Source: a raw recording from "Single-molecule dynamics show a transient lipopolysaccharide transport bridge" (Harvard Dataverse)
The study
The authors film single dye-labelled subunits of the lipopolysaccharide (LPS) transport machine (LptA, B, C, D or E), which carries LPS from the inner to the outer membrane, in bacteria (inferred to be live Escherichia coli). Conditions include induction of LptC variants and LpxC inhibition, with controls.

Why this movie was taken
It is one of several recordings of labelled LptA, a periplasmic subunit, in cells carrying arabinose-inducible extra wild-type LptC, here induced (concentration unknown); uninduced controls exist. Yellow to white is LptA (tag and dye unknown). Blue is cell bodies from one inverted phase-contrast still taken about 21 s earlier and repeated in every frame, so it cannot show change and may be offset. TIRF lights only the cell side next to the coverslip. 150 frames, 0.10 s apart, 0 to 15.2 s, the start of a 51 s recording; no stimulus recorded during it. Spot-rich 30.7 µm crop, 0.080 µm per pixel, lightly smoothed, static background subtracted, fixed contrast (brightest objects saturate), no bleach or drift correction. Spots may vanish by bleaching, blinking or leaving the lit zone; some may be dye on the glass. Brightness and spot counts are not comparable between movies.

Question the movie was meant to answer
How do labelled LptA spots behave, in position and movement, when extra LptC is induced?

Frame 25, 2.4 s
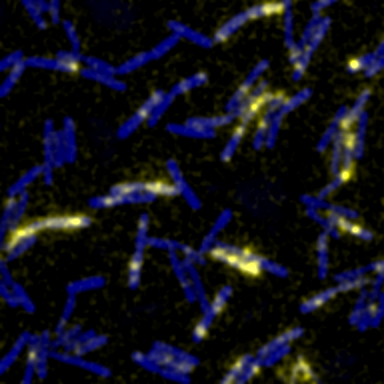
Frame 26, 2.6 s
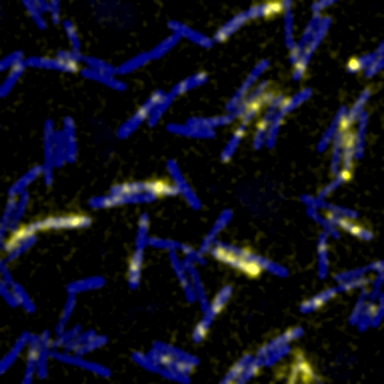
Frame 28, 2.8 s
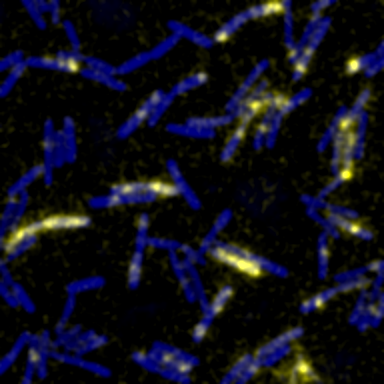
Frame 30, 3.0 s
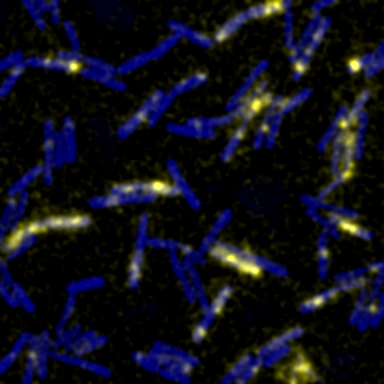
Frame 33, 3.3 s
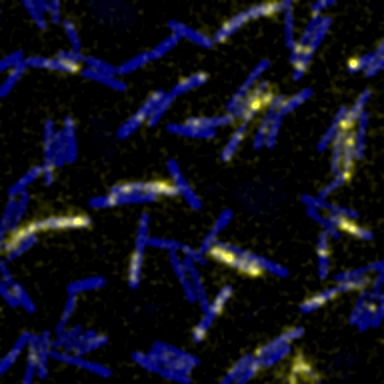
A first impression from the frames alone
A slowly creeping class of LptA between fixed foci and the blurred pool. Seen: compact LptA spots move about 0.9 µm along the short rod in 2 s, and a similar distance in the bottom group after staying put for seconds. From the notes' tracks this is roughly 0.05-0.1 µm²/s. Established: an LptA bridge tethered at both membranes should barely move, and free periplasmic protein should blur in 0.1 s. Inference: these molecules may sit on partial complexes in one membrane, as expected if extra LptC offers docking sites not linked to LptD/E. The notes' tracking gives about 37-46% near-stationary time here against 76-97% in two uninduced recordings, which points the same way. The control track counts are small, and load and arabinose effects are uncontrolled.

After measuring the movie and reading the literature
Extra LptC goes with slowly drifting LptA spots
In four recordings of bacteria making extra LptC, a membrane-anchored partner, more LptA spots slide slowly along the cell than in two recordings without it; why they slide was not tested, and the experiment was very probably designed to show this shift.

LptA is the soluble link of the bridge carrying LPS from the inner to the outer membrane. Held at both ends it should hardly move; free in the periplasm it should blur within 0.1 s. The first reader saw slow creeping and suggested LptA riding on complexes in one membrane only.

First, what is missing. There is no arabinose-only control, no marker for LptC or LptD, and no per-cell statistics. One test also went against a simple reading: simulated fixed spots plus a dense free pool at D=1, with no slow class, give 51% stationary and 28% creeping time, much like the main movie (51 and 19%).

Of the three named events, one is secure. In the short rod a compact spot slides about 1.1 µm in 1.8 s in a continuous band, better described by a smooth path than by two sites, with D about 0.05 µm²/s and wide error. The bottom-group spot stays fixed and then moves about 0.9 µm, but dims, so it may be two molecules. The upper-pole event is broad and crowded. Other spots stay put, so this is not drift.

The shift between conditions is seen in 4 of 4 induced against 2 of 2 uninduced movies: stationary time 51, 31, 49, 44% against 84, 94%. Isolated tracks and long tracks keep it. In the sparsest regions it shrinks to a few tracks, and long isolated tracks in one induced movie are mostly stationary. Uninduced movies still contain creeping tracks (5/39 and 4/27), so the change is in proportion, and speeds are continuous rather than a clear class.

Mobile spots per cell area are at least 3.6-fold higher with extra LptC, while stationary ones overlap between conditions. This suggests LptA added to new sites, or more LptA, rather than emptied bridges; labelling and crop choice differ, so counts are weak. Riding on unbridged LptC is the most economical cause, about 50%, and is untested. LptA level does depend on its docking partners, and the speed is of the order published for a protein at the E. coli inner membrane. The nearest paper I opened reports the converse: TolA slows when linked to the outer membrane.

The source paper could not be read. Its title and the label "Figure 2 panel efg" make it very probable that this comparison is its own result. I score the shift as sound but expected. Two-colour tracking of LptA with LptC and LptD at matched label density, plus arabinose alone, would decide it.

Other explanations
A. Tracking artefact of a dense, moderately fast pool, for much of the movie-wide effect: about 20%. For: the D=1 mixture above; D=1 at 60 per cell gives 1.4 false tracks of at least 15 frames per cell; induced movies are denser; the contrast shrinks in the sparsest regions. Against: D=1 at 15 per cell and D=3 at 60 give no such long tracks; the effect persists in isolated tracks. The isolation filter was not itself run on the simulations, and no free D was measured here.
B. More LptA, because docking partners stabilise it: about 15%. For: LptA falls when partners are depleted, and stationary spots do not decline. Against: surplus free LptA should blur unless it binds something. LptA level was not measured.
C. Stuck dye inflating the uninduced stationary fraction: about 10%. For: some bright fixed spots lie at cell outlines. Against: only 1 and 6 off-cell tracks in these movies. It would not remove the gap of at least 3.6-fold in mobile spots.
D. Dye load, growth or arabinose itself: about 5% alone, untested. Against load: the induced movie named 05dye (half dye inferred) has the same overall mix.
E. Successive molecules lighting at neighbouring sites: disfavoured for the short rod (two-site model), open for the bottom group, likely for the upper pole.

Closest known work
Nearest opened: PMC5852019 (by keyword). Same: single-molecule TIRF in E. coli; linking the two membranes with colicin slows inner-membrane TolA to outer-membrane-like mobility, the converse of this. Differs: TolA, not LptA. Left as new beyond it: only that LptA mobility shifts with extra LptC, probably the source paper's own result.
PMC10842706 (source): could not be opened. 
PMC5147803 (opened): TonB and FepA confined diffusion; other proteins, faster sampling. 
PMC12594526 (opened): RNase E at the inner membrane, D 0.018 µm²/s, same order as our mobile tracks; unrelated pathway. 
PMC8727689 (opened): LptA level depends on docking partners; no tracking. 
PMC12498426 (opened): cites the source; LptC in vitro. 
PMC12738788, PMC13742822 (opened by keyword): structures, no tracking found. 
PMC9972910, PMC10794137: search only.

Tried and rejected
Stage drift, repeated frames: none. Two-site blinking for the short rod: disfavoured. Sparse free pool as source of long tracks: rejected; dense D=1 pool: not rejected. Discrete classes: not shown. The 3-component fit to log D is not evidence, because values were floored at 3e-4 and make a spike; induced long tracks spread continuously. Track-level P (8e-10) is not used, since tracks in a movie are not independent.
Other results against: in the induced 05dye movie the 18 long isolated tracks are mostly stationary (61%, median D 0.0025), and 11 creeping tracks lie outside its cell mask, so that mask is unreliable. The slow positive control is only partly recovered as creeping (48% in one run, 65-67% in another), the rest mostly as 0.01-0.03.
Excerpting: each movie is the first 15 s of a spot-rich crop with its own contrast and smoothing, so spot density and counts may be skewed by selection. Projection of a curved surface and TIRF shorten paths and lower D. Neither can make the smooth slide in the short rod.

